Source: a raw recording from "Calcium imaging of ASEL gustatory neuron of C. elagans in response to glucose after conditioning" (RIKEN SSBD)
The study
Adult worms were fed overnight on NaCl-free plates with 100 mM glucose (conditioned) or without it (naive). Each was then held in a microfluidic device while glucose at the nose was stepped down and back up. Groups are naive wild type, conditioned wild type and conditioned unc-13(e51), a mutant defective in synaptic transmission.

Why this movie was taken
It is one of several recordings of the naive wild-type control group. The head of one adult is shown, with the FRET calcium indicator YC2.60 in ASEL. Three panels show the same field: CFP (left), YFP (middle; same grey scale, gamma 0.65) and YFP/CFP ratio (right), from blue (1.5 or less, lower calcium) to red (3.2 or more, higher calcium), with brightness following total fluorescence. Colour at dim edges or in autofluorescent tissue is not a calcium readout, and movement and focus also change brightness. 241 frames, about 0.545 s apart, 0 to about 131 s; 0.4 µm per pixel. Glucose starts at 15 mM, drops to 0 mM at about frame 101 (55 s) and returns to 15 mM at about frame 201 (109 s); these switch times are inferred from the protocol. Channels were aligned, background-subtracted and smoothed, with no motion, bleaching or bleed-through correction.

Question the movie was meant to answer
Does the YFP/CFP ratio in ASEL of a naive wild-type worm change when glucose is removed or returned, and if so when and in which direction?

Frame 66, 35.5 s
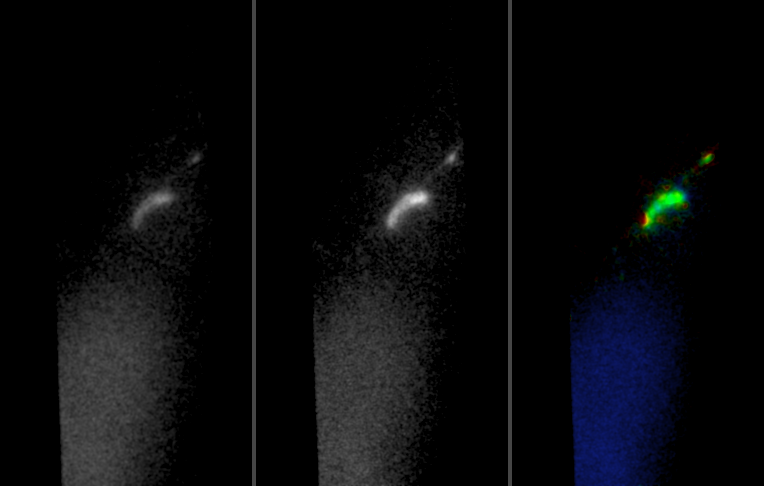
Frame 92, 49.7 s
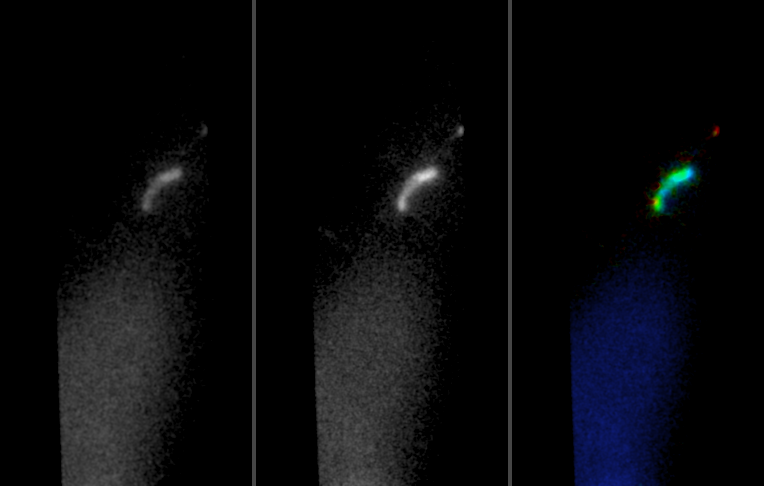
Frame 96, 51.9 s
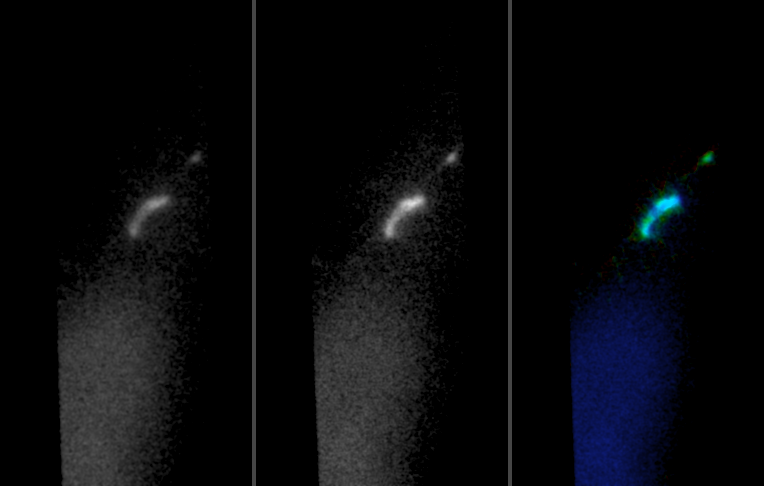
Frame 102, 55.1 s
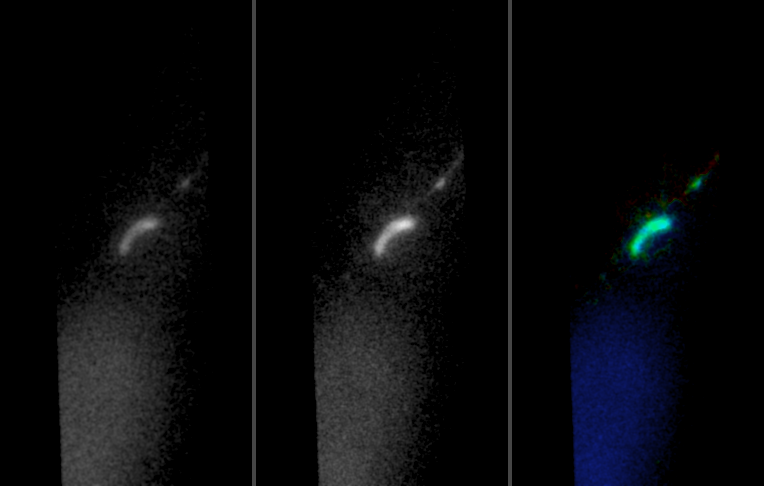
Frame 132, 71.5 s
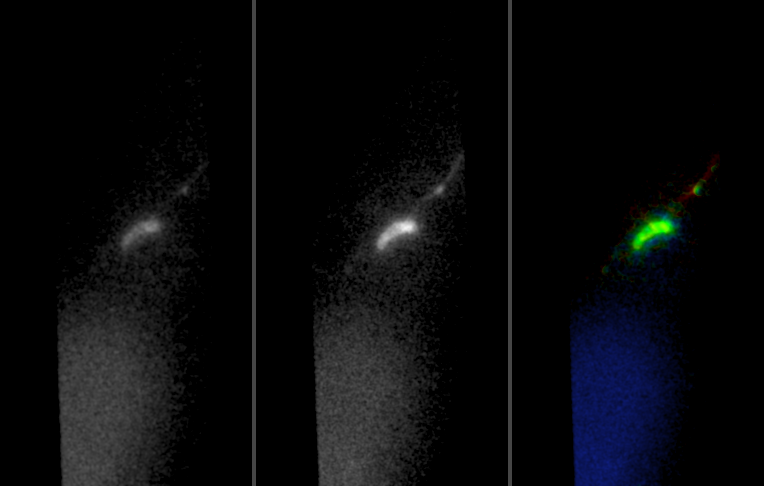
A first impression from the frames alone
ASEL behaves as an OFF cell at the inferred glucose removal, opposite in sign to its NaCl response. Seen: the cell-body ratio drifts down to about 1.8, jumps at 55.1 s and reaches about 2.9 by 57-58 s. CFP dims while YFP brightens, the head is nearly still and the autofluorescence is steady. Known: ASEL is excited by rises in NaCl. Supported by the notes: three other naive worms, one conditioned worm and one conditioned unc-13 worm turn upward at the same moment. Inference: glucose may tonically suppress ASEL, with removal releasing it, or the cell may sense the osmotic or flow change. A reversed solution sequence would be the simplest artefact, because the switch times come from the protocol.

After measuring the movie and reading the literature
Taste neuron fires when glucose is taken away
In all six worms examined, a taste neuron best known for responding to rising salt became active when glucose at the nose was removed, as the study behind the movies already reported.

Limits first. These movies contain no mock switch, osmotic step, valve log, salt step or ASER recording, so what the switch delivered, and the comparison with salt, come from the paper rather than the pixels.

What is seen is clear. In this naive worm the ASEL ratio is 1.80 at frame 100, climbs from frame 102 and reaches 2.94 by frame 106, with CFP falling as YFP rises. The dendrite rises as well, noisily. The head is still during the rise, but it moved about 27 px just before, and this worm also has unprompted transients as large.

The case therefore rests on timing across animals. In 6 of 6 movies, four naive, one conditioned and one conditioned unc-13, the steepest rise enters frame 102 or 103. Random alignment never matched this in 50,000 draws, for all six, for the naive four, or for the five other movies alone. The step survives correction for position and cell area in 6 of 6. CFP falls in 6 of 6, but YFP rises in 5 of 6, naive 13 being flat and moving strongly. In naive 8 the rise is smaller than several of its own transients, so that trace alone would prove nothing.

The other half of an OFF cell, a fall when glucose returns, is weaker here. It stands out clearly in 2 of 6 movies, both conditioned; naive 6 is suggestive; the four naive worms together give p = 0.17. The unc-13 fall begins before the inferred return. I claim only activation at removal.

The source paper, PMC10503759, reports exactly this. Its abstract says ASEL activity increases when glucose decreases. Its Results and Fig 2C-D caption give 14 naive, 13 conditioned and 12 conditioned unc-13 worms, a silent ASER and a rapid drop on return. It contrasts this with activation by increased Na+, while noting that worms raised without NaCl show little ASEL response to Na+. The opposite sign therefore compares differently prepared animals.

Reversed solutions are contradicted by the stated protocol. An osmotic cause is weakened by glycerol adjustment to 350 mOsm. Flow is made unlikely mainly by the silent ASER. The unc-13 response argues against a need for unc-13-dependent transmission, but the paper leaves neuropeptides open. Tonic suppression by glucose is a guess. The observation is real, the OFF reading at removal is sound, and nothing of it is new.

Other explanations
Flow or valve artefact, about 3%. No mock switch was found in the passages read. Against: ASER is reported silent under the same step, although the S2 caption mentions conditioned worms only. My earlier argument from the opposite switch is weak: a clear fall is seen in only 2 of 6 movies.
Osmotic change, about 2%. The buffer was adjusted to 350 mOsm with glycerol; the text does not say outright that each solution was matched.
Reversed solution order, about 1%. Methods and the Fig 2C caption state 15 to 0 to 15 mM; no valve log.
Spontaneous transients or movement, below 1% as the cause across movies: 6 of 6 alignment, p about 2e-5; ratio change is uncorrelated with speed (-0.04 to 0.14). For naive 8 alone it could not be excluded (17 of 193 windows as large). Naive 13 moved strongly at the switch (9.5 px per frame), so its single trace is weak too.
Focus, bleaching, background: ring subtraction gives the same traces; a within-two-frames rise is not bleaching.

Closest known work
PMC10503759 (opened): nearest, same experiment and same finding, including opposite sign to Na+ and the unc-13 response. Nothing is left as new; only single-worm detail (unprompted transients, weak naive return falls) is added.
PMC8429449 (opened): ASEL responds to NaCl increases, ASER to decreases, in glycerol-adjusted buffers; salt, not glucose, in the passages read.
PMC6333676 (opened): ASE control of AIB as NaCl changes; salt only in the passages read.
PMC6401061 (abstract only): NaCl depolarises ASEL.

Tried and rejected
Could image processing produce it? Smoothing, per-frame background subtraction and the shared 8-bit gamma scale cannot create a step shared at frames 102-103 in six separate files. They can change its size, as can the few saturated YFP pixels. Each trace is one cell averaged over its own ROI, with no averaging over worms and no frames skipped or duplicated. Ring subtraction, fixed ROI, sliding-window null, joint random-time null and position/area regression did not remove the step. The null treats windows as independent draws, so its p is approximate. The same detector finds other visible transients. Rejected: my first-draft use of the fall at return as general evidence. Searches for other ASEL OFF responses or sugar-sensing neurons found nothing closer.

